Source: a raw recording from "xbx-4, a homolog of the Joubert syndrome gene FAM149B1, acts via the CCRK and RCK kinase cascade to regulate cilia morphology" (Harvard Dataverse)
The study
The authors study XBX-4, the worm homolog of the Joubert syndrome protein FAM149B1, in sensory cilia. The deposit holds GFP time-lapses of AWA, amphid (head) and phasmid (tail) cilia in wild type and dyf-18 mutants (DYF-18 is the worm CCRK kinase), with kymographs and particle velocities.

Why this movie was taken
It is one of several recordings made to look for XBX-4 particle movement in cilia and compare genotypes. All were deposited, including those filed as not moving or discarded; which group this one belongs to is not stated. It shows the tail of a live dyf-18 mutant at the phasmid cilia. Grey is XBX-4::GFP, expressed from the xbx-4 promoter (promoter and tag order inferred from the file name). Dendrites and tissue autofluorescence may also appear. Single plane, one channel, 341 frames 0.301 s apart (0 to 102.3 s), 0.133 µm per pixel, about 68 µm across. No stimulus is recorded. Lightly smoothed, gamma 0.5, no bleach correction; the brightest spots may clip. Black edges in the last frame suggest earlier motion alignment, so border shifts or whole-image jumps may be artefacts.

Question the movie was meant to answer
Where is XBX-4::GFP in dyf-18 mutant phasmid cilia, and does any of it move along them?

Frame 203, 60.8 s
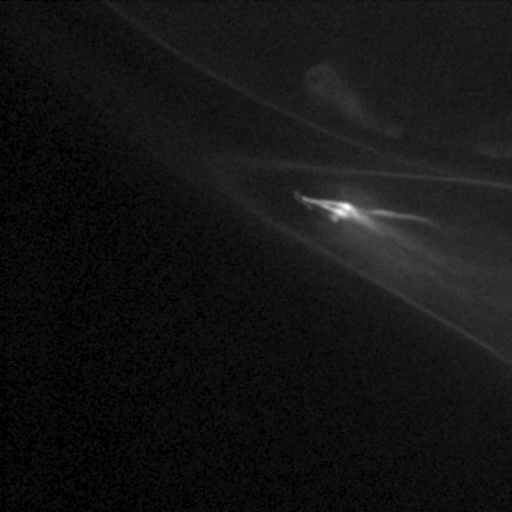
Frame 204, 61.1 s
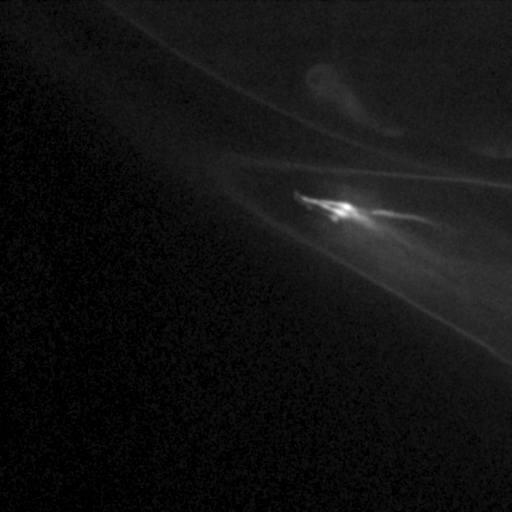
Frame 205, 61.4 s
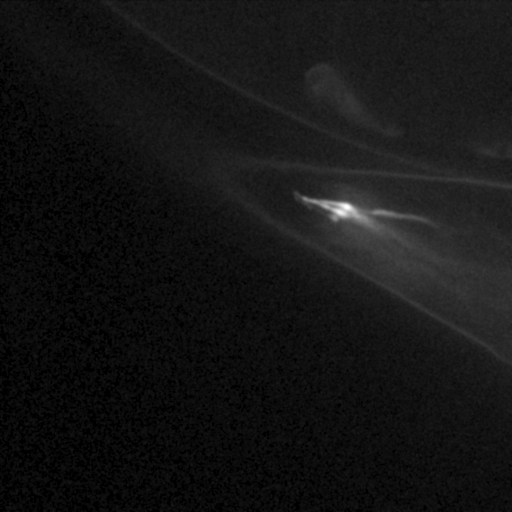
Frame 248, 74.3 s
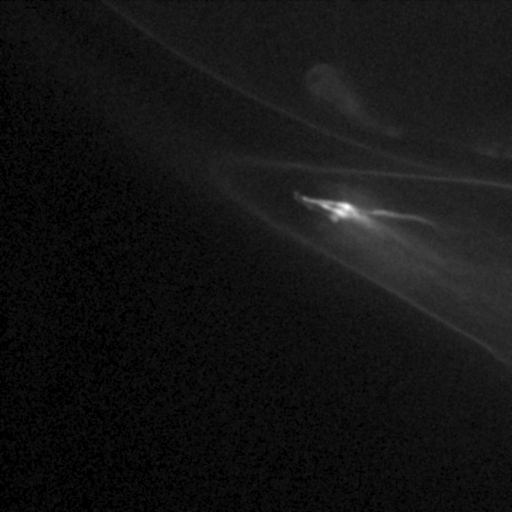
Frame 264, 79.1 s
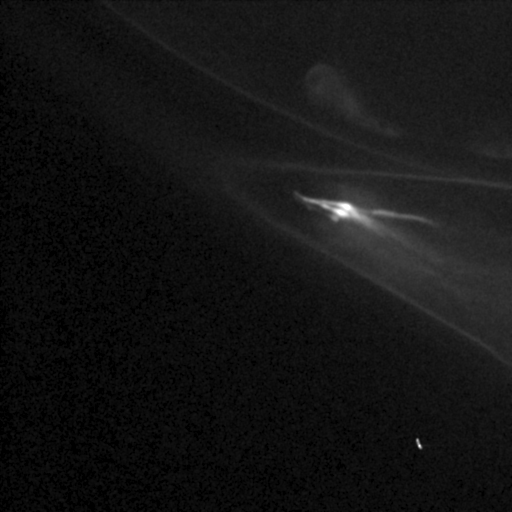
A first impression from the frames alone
One XBX-4 enrichment moves slowly near the base, then runs two to three times faster in the distal shafts. The tracked enrichment goes from about 1.7 µm near 69 s to 2.4 µm at 74.3 s (about 0.15 µm/s), then from 3.7 to 5 µm between 79 and 82.5 s (about 0.35 µm/s). The movie as a whole shows the same pattern: mostly 0.1 to 0.2 µm/s proximally and up to 0.4 µm/s distally. Normal anterograde IFT in C. elegans also quickens where slow kinesin-II hands over to fast OSM-3. XBX-4 may therefore ride trains whose handover still occurs in the dyf-18 mutant but at a scaled-down pace, or it may spend less time detached in the distal segment. The change also falls near where the two shafts converge, so a switch from one cilium to the other, or a bend in depth, could mimic it. The motion comes from the earlier tracking, because a contrast of 10 to 30% is not reliably visible in the contact sheets.

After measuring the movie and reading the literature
Tagged ciliary protein seems to speed up outward
In one worm lacking the kinase DYF-18, a patch of the ciliary protein XBX-4 crept near the base of a tail cilium and a patch then ran about three times faster further out, but two cilia merge in the image at that very place and no other animal clearly showed the same step.

In this dyf-18 tail two phasmid cilia leave bright bases, run side by side and merge in projection about 2.5-3.5 µm out. XBX-4::GFP moves in them: separate kymographs show enrichments travelling outward, while a faint third shaft and the anterior strand show none.

The decisive test, following one enrichment through separated cilia, cannot be done in this single plane, and that limits every claim here. The projection could have produced the step.

The reported ridge is real. On the lower cilium it takes 7.6 s from 2.0 to 3.0 µm, then about 5 s from 3.0 to 5.0 µm; a two-speed fit gives 0.12 then 0.37 µm/s with the break at 2.9 µm and 75.9 s. It survives 16 of 16 analysis choices, appears in a 2D peak search, and constant-speed tracks of the same contrast imitate both its ratio and its fit gain with P=0.005. A sudden refocus at 78.0 s falls inside the track but after the break.

Across the movie the evidence is thinner. Of ten fits, three reject constant speed alone, and two of those share one distal run, so 2 of 6 distal runs. Averaged traffic is clearer: 0.17 µm/s in the upper cilium strictly before the junction and 0.46 µm/s in the merged shaft, unchanged without the candidate. But lower-cilium speed before the junction could not be measured, so the faster merged traffic may include trains that were always fast. An upper enrichment also reaches the junction with the candidate, and a centroid test could not assign the run.

I therefore rate true acceleration at 45% and a merge at 35%. If acceleration is true, its place is unremarkable: the slow shaft is the first 1-1.5 µm past the basal swelling, and wild-type kinesin-II in print rises from 100 to 350 nm/s across the transition zone and is faster beyond. A middle-to-distal motor handover is not needed, and no motor or transition-zone marker was imaged.

Other movies do not support a rule. The clear step repeats in 0 of 5; only two had tracks. In dyf-18_152 seven tracks run at 0.21-0.35 µm/s, slowing slightly outward. In wt_195 one track speeds up and one does not, at 0.32-0.39 µm/s overall, so a scaled-down mutant pace is not established.

The deposit includes the authors' velocities, but the paper could not be opened. Verdict: the ridge is confirmed, its being one accelerating enrichment is unproven, and a preserved handover in dyf-18 is not shown.

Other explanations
1. Merge or identity switch: slow upper-cilium traffic and faster lower-cilium traffic share the merged shaft. About 35%. For: upper pre-junction 0.17 µm/s, lower not resolved, merged 0.46; an upper enrichment and the candidate reach the junction together (upper 4.0 µm at 77.7 s, lower 3.5 µm at 78.0 s, which is the same image position); perpendicular centroids could not assign the run. Against: three upper fits continue past the junction without a rival slow track; power at 0.16 µm/s falls to 0.44 of peak in the merged shaft, so persistent slow traffic is not seen there.
2. Dwell or flicker at a fixed bright spot at (326,206), then departure: about 12%. For: absolute peak moves about 2 px in 4.5 s. Against: the relative ridge advances; the upper cilium is slow without that spot.
3. Scaled-down kinesin-II to OSM-3 handover in dyf-18: about 10%, a subset of the best explanation. No motor marker, only 2 wild-type tracks at similar overall speed (0.32-0.39 µm/s), not seen in dyf-18_152.
4. Tilt in depth: about 5%. Needs near 70 degrees in a shaft that stays in focus.
5. Drift, refocus or noise alone: about 3% for the candidate (P=0.005), but not excluded for the 7 weaker fits.

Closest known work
Nearest opened: PMC11043347 (passages), C. elegans chemosensory cilia, single molecules: kinesin-II rises from about 100 to 350 nm/s across the transition zone, faster after about 1 µm, with a handover zone beyond. Same: slow then faster anterograde profile of similar size. Left as new: only that the tagged protein is XBX-4 and the animal dyf-18, in one movie.
PMC3555962 (opening seen, not opened): two motors in the middle segment, OSM-3 alone and faster in the distal segment; mutants uncouple them.
PMC11217292 (passages opened): DYF-5 phosphorylates the OSM-3 C-terminal fragment in vitro; middle and distal IFT speeds measured. Not XBX-4 or DYF-18.
PMC9391949 (opened): same laboratory; DYF-18, DYF-5, XBX-4 and cilia length, no transport speeds.
PMC3555793 (opened): RCK kinases and IFT speed in mammalian cells.
PMC13126320 (passages opened): xbx-4 behaviour; no transport in the passages.
PMC8692433: source paper, could not be opened.

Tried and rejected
Rejected as the cause of the candidate: image drift; the refocus at frame 260, since the break is 2 s earlier and dropping 60-89 s leaves the upper-cilium and merged speeds; constant speed plus noise at matched contrast, P=0.005, with injected steps as positive control; path drawing (2D peak search). Inconclusive: perpendicular centroids; lower-cilium speed before the junction; three movies without tracks. Withdrawn: that several independent tracks each show acceleration; most do not reject constant speed alone.

